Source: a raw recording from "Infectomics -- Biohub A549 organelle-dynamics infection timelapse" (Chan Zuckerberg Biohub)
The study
The archive films live A549 human lung adenocarcinoma cells carrying fluorescent organelle reporters, with or without flavivirus, by label-free and light-sheet microscopy. With this marker, six fields were filmed of Zika virus infection (well B2) and six of uninfected control (well B1).

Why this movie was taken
It is one of the Zika fields (MOI 5), part of a systematic collection and not chosen for any event. Top panel: fluorescence, green = TOMM20 (mitochondria), magenta = mCherry viral infection sensor. From general knowledge, not the record, such sensors are anchored in the endoplasmic reticulum and their fluorescent part enters the nucleus once cut by the viral protease. Bottom panel: label-free phase of the same field, one plane. 66 frames, 30 min apart, 3.5 to 36 h after infection (taking the archive's 'hours post perturbation' as the first frame); 0.186 µm per pixel. Fluorescence is a projection that may not span the whole cell depth, reduced in size, at gamma 0.7 with fixed contrast; the brightest parts can saturate. Bleaching, drift and focus are uncorrected. Fields of one well may overlap.

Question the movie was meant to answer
Do the mitochondria, the sensor's brightness and location, and the cells' shape change over this period of Zika exposure, and if so when and in which cells?

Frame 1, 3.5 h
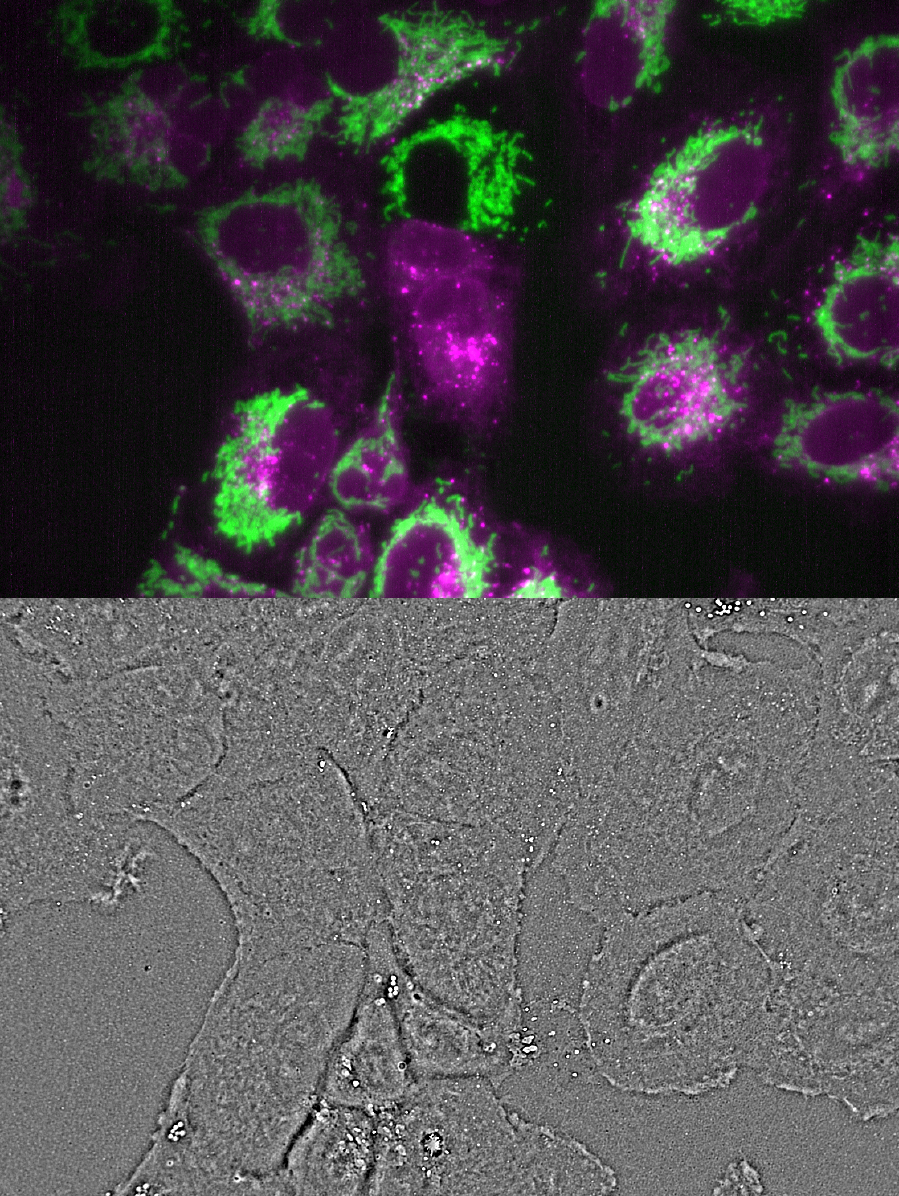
These A549 cells are flat lung epithelial cells whose mitochondria, marked by TOMM20 in the outer membrane, continually move, fuse and divide. Zika enters by endocytosis and is translated at the ER into a polyprotein that host proteases and viral NS2B-NS3 cut apart. That protease should also release the sensor's mCherry into the nucleus. The film asks whether this happens, and whether mitochondria and cell shape change with it.

At 3.5 h the cells look healthy: they are spread, with thin ruffled margins facing the open gaps, and mitochondria form dense tubular networks around or to one side of the nucleus, with a few separate short tubules farther out. A small group of compact, steep-edged cells sits among them; the bright granules over that spot are fixed marks in the optics, not cell contents.

Many nuclei already carry diffuse mCherry. Uninfected fields look the same at this time, and in other A549 cells with a Zika protease sensor the first nuclear signal came at 8-9.5 h (PMC5850402), so this is baseline leak or cleavage. The perinuclear mCherry puncta are possibly lysosomes, where mCherry resists degradation.

Reporter levels vary between cells. One TOMM20-bright cell has a dark nucleus and almost no sensor, so it could be infected without reporting it; just below it, a sensor-bright region with two nuclei, either a binucleate cell or two neighbours, shows almost no TOMM20, so its mitochondria cannot be followed.

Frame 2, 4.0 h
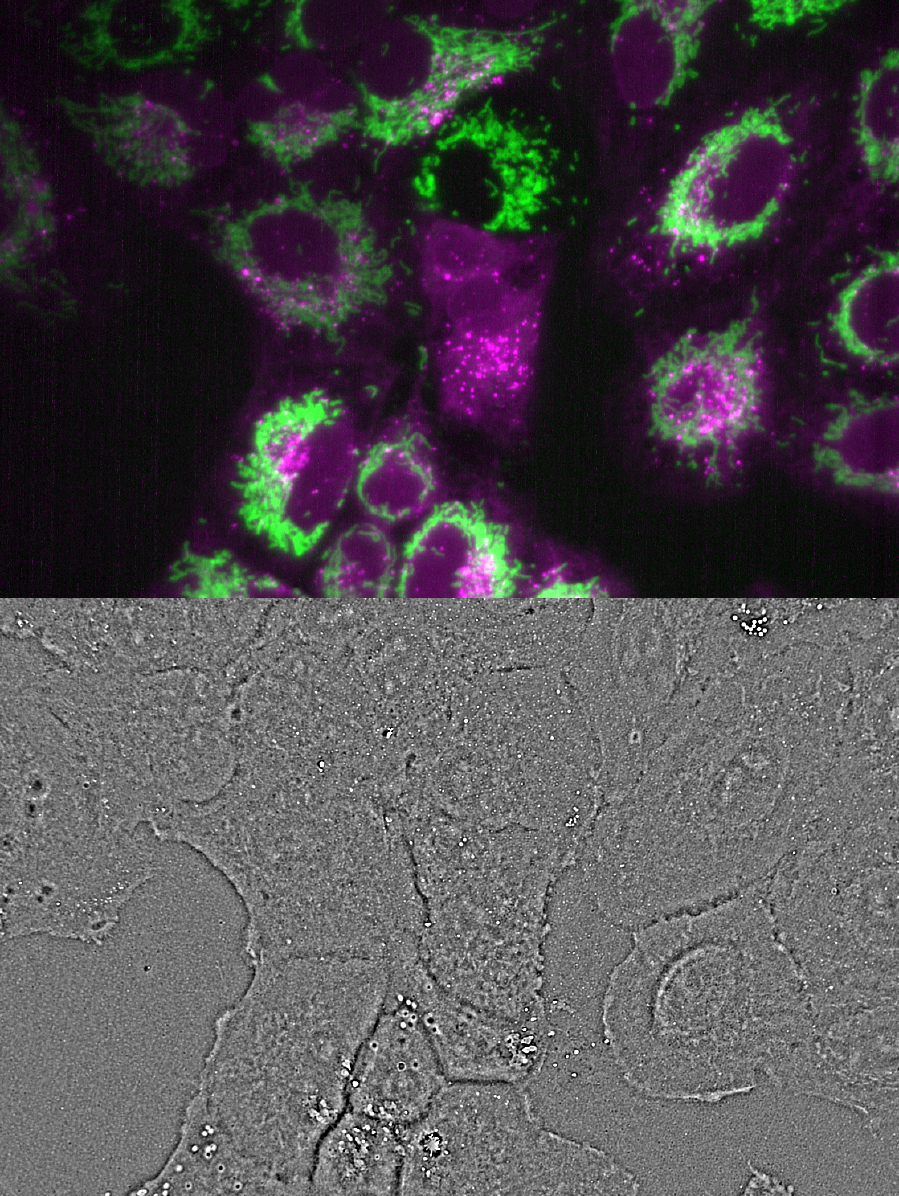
The cells are mainly rearranging organelles, with no convincing sign of viral protease activity: nuclear mCherry has not clearly risen over cytoplasmic signal in any cell.

In the sensor-bright region, mCherry puncta that had clustered beside the lower nucleus are now scattered through the cytoplasm. If they are lysosomes, as suspected, the likely cause is a shift in microtubule transport from inward dynein toward outward kinesin movement. This happens in uninfected cells too.

Just above, the TOMM20-bright cell's mitochondria look shorter, thicker and more separated, with gaps in the perinuclear ring. Neighbours remain tubular, which argues against field-wide defocus. Fission or mild stress is possible, but one interval cannot show that it lasts.

In the compact group, the upper small cell has largely withdrawn its mitochondria-filled tapered extension and broadened. Its nucleus, earlier indented or lobed, now appears round and ringed by mitochondria. This is probably a change of shape within a crowded group; one interval cannot show whether it lasts.

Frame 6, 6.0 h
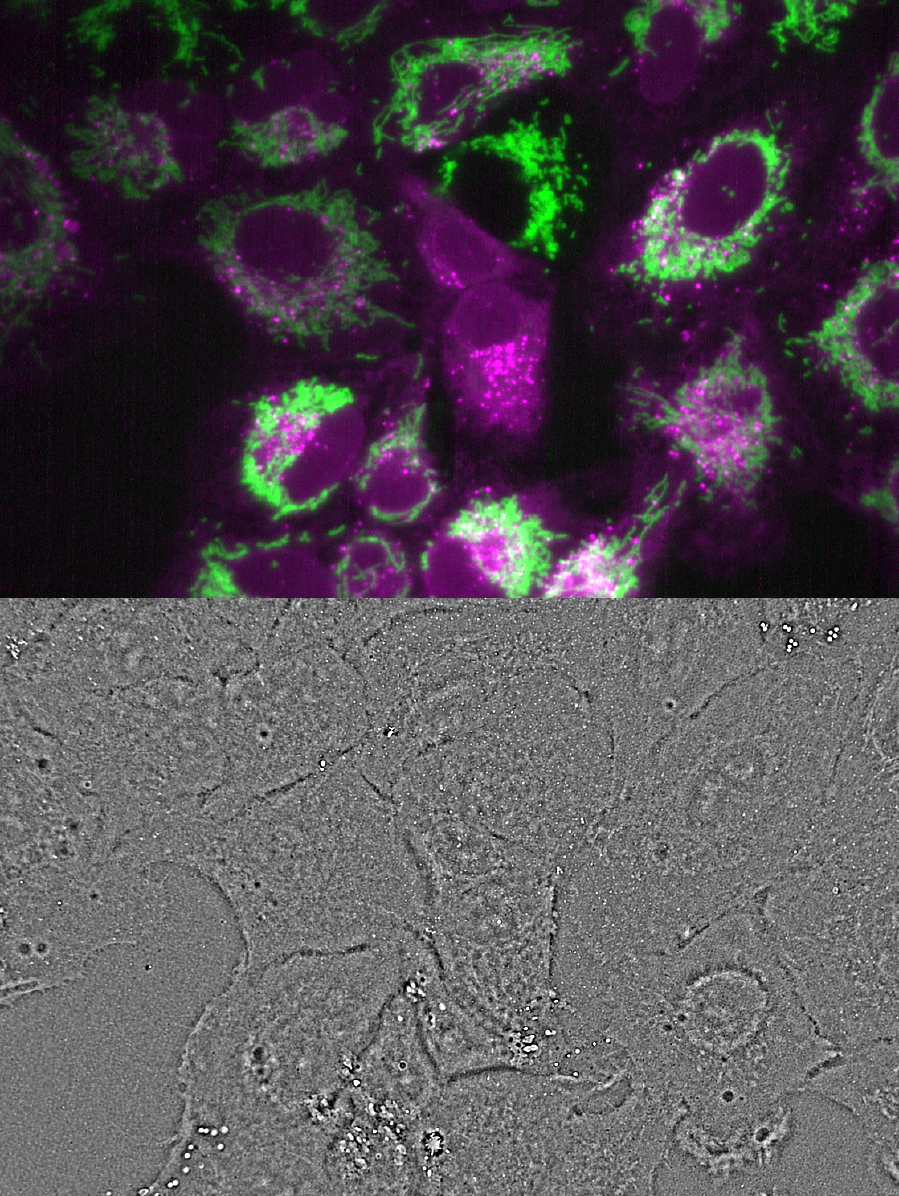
The cells are mainly migrating and spreading, with still no convincing sign of viral protease: nuclear mCherry has not clearly risen over cytoplasmic signal. The cell at the right of the central gap shifts its ruffling edge and sends mitochondrial tubules outward, while a lower neighbour extends a mitochondria-filled process. The gap narrows, probably through actin-driven lamellipodia and microtubule transport.

The sensor-bright region now looks like two cells, as a boundary has sharpened between the nuclei and the upper cell has drawn out a tapered end. Puncta in the lower cell regather beside its nucleus, so their scatter was temporary.

The TOMM20-bright cell keeps short, separate mitochondria, increasingly massed on one side of its nucleus. The elongated cell above instead spreads long tubules around its nucleus, so fragmentation is not general and cannot be assigned to Zika.

The upper small compact cell indents its nucleus again, then regrows its extension, so it is changing shape reversibly.

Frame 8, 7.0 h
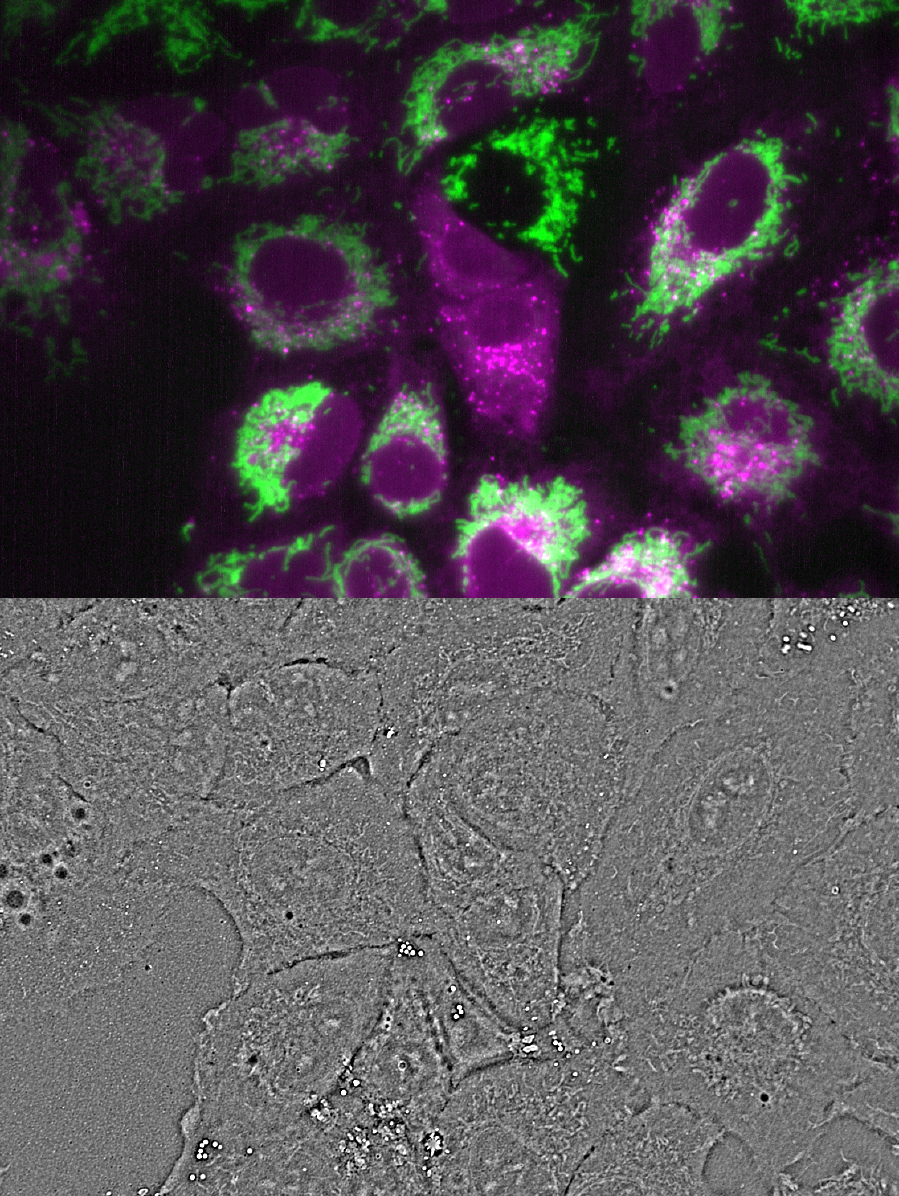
The cells keep changing shape reversibly, and no cell clearly raises nuclear over cytoplasmic mCherry. The lower neighbour has withdrawn its mitochondria-filled process, and the cell right of the central gap has pulled its outlying tubules into a compact mass around its nucleus. Both probably reflect protrusion–retraction cycles, with mitochondria following the microtubules. The upper-right cell instead draws its network into a tapered tail, as a polarizing cell would.

At the left gap, the cell margin ruffled, then showed several large phase-dark round bodies, possibly macropinosomes. Vacuoles are reported in late Zika infection elsewhere, but this observation is too early and unspecific to assign to virus.

In the sensor-bright region, puncta partly spread again around the lower nucleus. A seam still runs between the two nuclei, favouring two cells.

The TOMM20-bright cell's one-sided massing did not last: short rods again line more of its nucleus.

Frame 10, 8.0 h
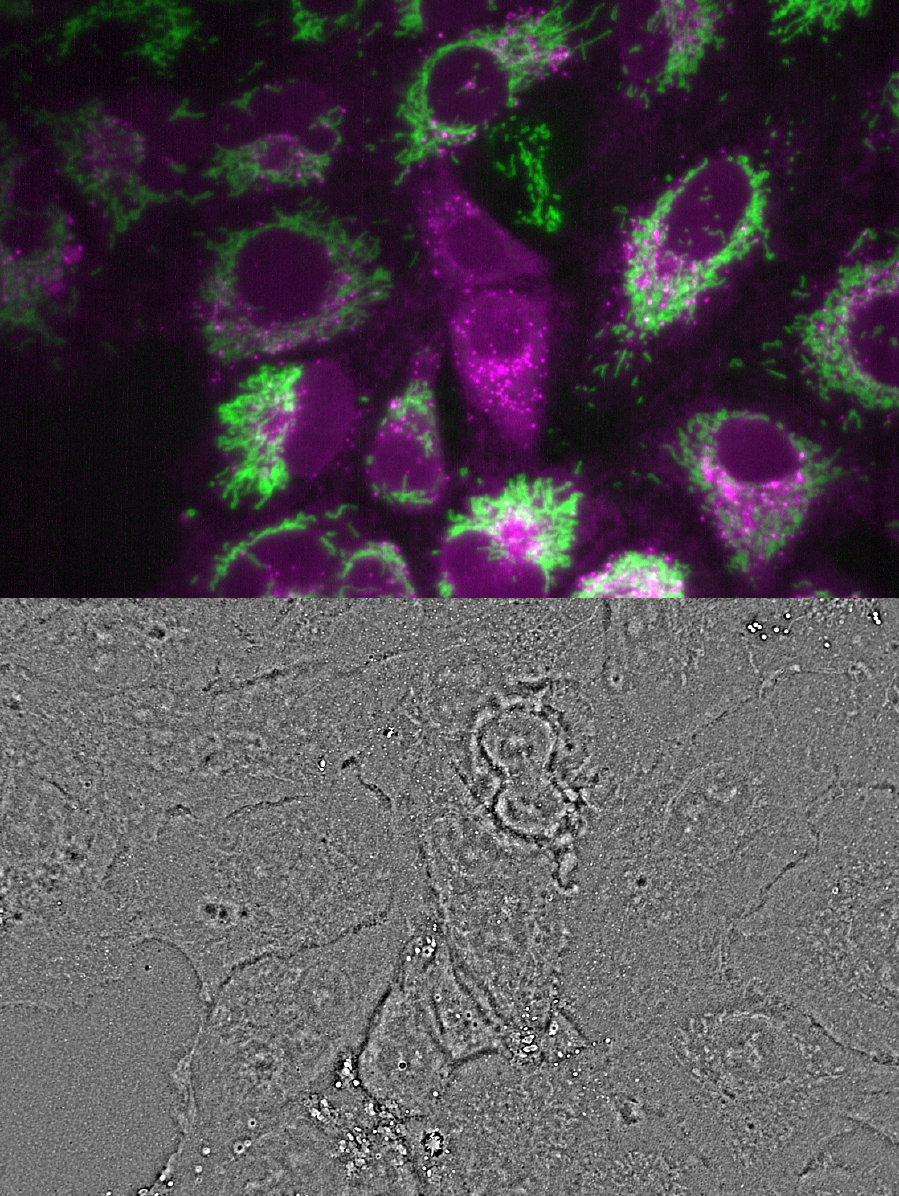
The TOMM20-bright, sensor-poor cell has abruptly left its flat shape and is probably dividing. It was still spread at 7.5 h, but by 8.0 h it is a refractile two-lobed body with a waist, as expected of a rounded cell in cytokinesis; a contracting, dying cell is less likely but not excluded. Most of its TOMM20 disappears except a strip of short mitochondria, probably because the rounded cell rises beyond the projected depth. Mitochondria normally fragment before mitosis through Drp1, so this cell's short rods may partly reflect preparation for division, though they appeared hours earlier.

The compact cell at lower right flattens and becomes triangular, its mitochondria and puncta moving off the nucleus and massing on one side. Its nuclear mCherry looks clearer because it is uncovered, which is not evidence of viral protease; no other nucleus clearly brightens.

A sharper boundary in the sensor-bright region again favours two cells. The round bodies beside the left gap are no longer distinct, consistent with short-lived macropinosomes.

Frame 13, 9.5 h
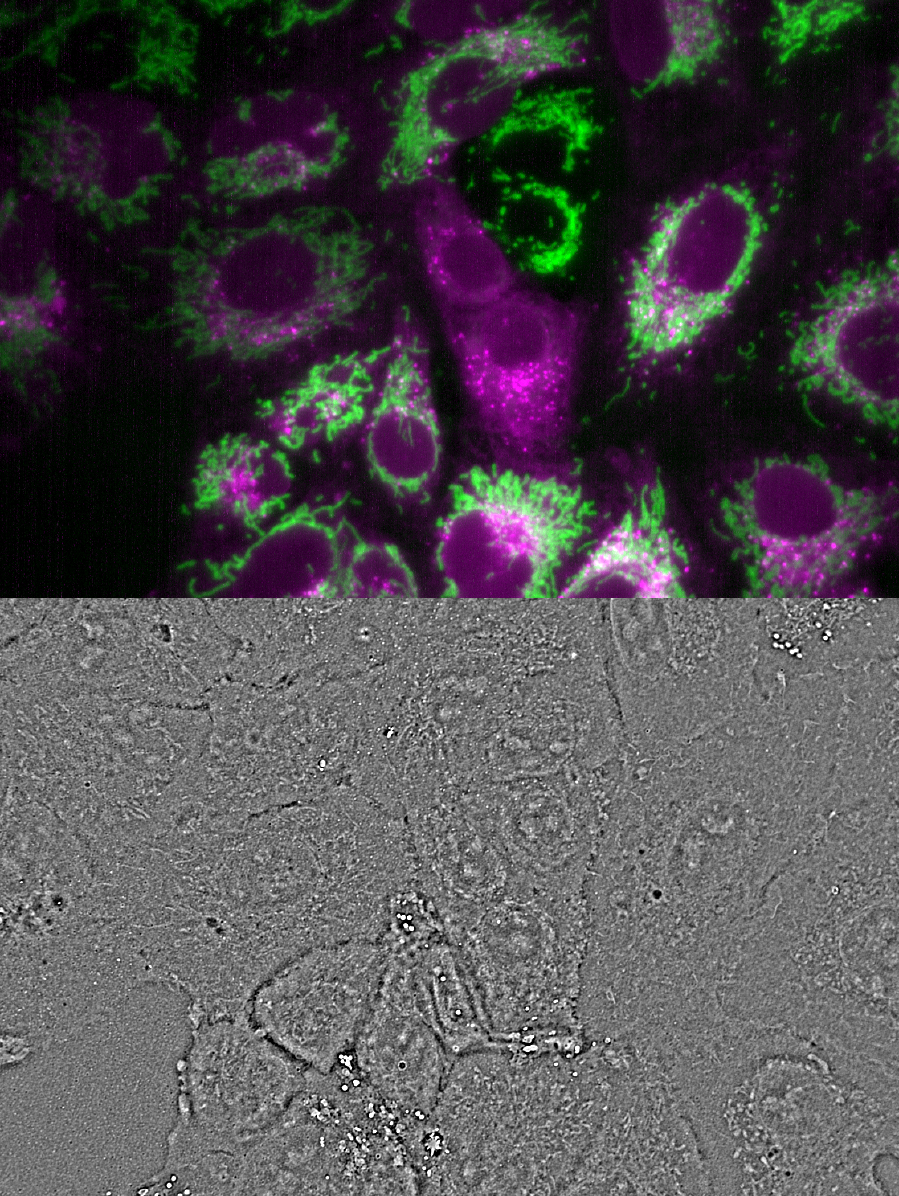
Two cells have now completed division, so at least these cells were still cycling about 9 h into Zika exposure. The TOMM20-bright cell's two lobes flatten by 8.5 h into daughters that share its mitochondria, now crescents of mostly short rods beside each dark nucleus. This makes the contraction and death alternative very unlikely. Because short rods persist after division, its earlier fragmentation may be a lasting trait of this cell rather than only preparation for mitosis.

The cell beside the left gap divides faster than the sampling resolves: spread at 8.5 h, rounded and oval at 9.0 h, two flattening daughters at 9.5 h. Its mitochondria disperse, then separate into two groups. Its distinct nuclear mCherry vanishes on rounding, probably because nuclear envelope breakdown releases it, and neither daughter has clearly regained it. Division can therefore reset the sensor's nuclear signal without any change in viral protease.

Elsewhere no nucleus clearly brightens over cytoplasm, and puncta in the lower sensor-bright cell crowd below its nucleus again.

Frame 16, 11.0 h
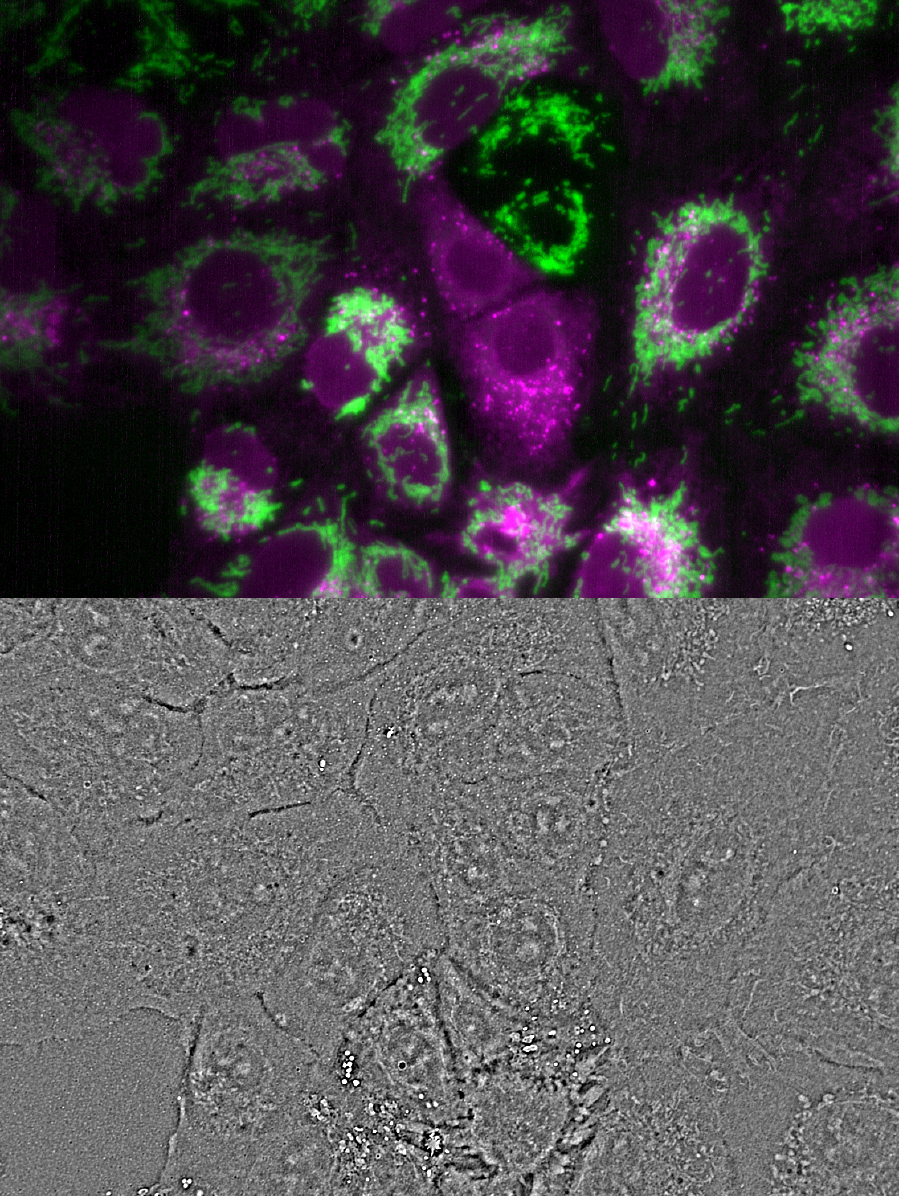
The daughters of the cell beside the left gap rebuild their nuclei and refill them with mCherry. The signal reappears by 10.0 h, and by 11.0 h both have distinct nuclei about as bright as their neighbours', with mitochondria massed on the far sides. This fits nuclear envelope reassembly and reimport of mCherry already free before division, so recovery here needs no new viral cleavage. Elsewhere no nucleus clearly rises over cytoplasm.

The large cell just below the sensor-bright pair contracts mainly between 10.5 and 11.0 h. It first spreads its mitochondria around the nucleus, then shrinks to a spiky outline with retraction fibres. Its broad nuclear mCherry is lost from view, leaving a small dark centre. It is probably entering mitosis, but stress-driven contraction, viral or not, remains possible until daughters or blebs appear.

A dark seam now separates the sensor-bright nuclei, strongly favouring two cells. The lower cell's puncta spread again. The TOMM20-bright daughters still carry short rods.

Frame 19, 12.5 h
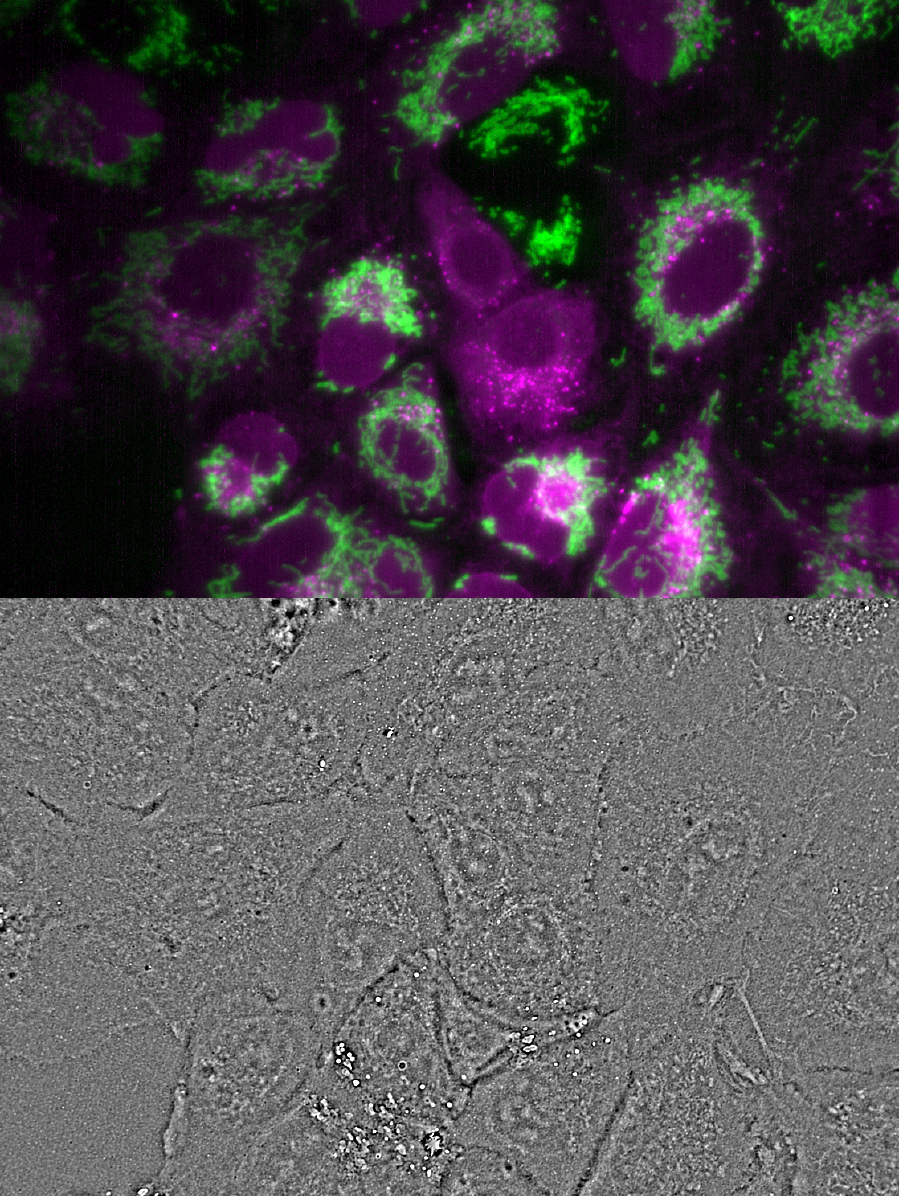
The contracted cell below the sensor-bright pair spreads again without visible division. By 11.5 h its retraction fibres are gone and its margins are smooth. Nuclear mCherry, absent from its small dark centre at the height of the contraction, is back within half an hour in a lobed outline, and by 12.5 h a single large nucleus lies beside a dense mCherry cluster ringed by mitochondria, probably near the centrosome. No daughter pair appears. A transient actomyosin contraction that lifted or briefly ruptured the nucleus fits, because the mitochondria stayed networked; a mitosis abandoned before cytokinesis is not excluded. The return to its earlier level needs no protease activity, and no other nucleus clearly rises over cytoplasm.

The two TOMM20-bright daughters diverge. The lower one gathers its perinuclear ring into a compact mass on one side by 12.0–12.5 h, while the upper keeps an arc whose mitochondria look longer, weakening the idea of lasting fragmentation. The lower cell stays flat, so inward microtubule transport is more likely than rounding; early stress remains possible.

A granular, refractile, bleb-like structure appears at the upper field edge from 12.0 h; it could be a ruffling or dying cell.

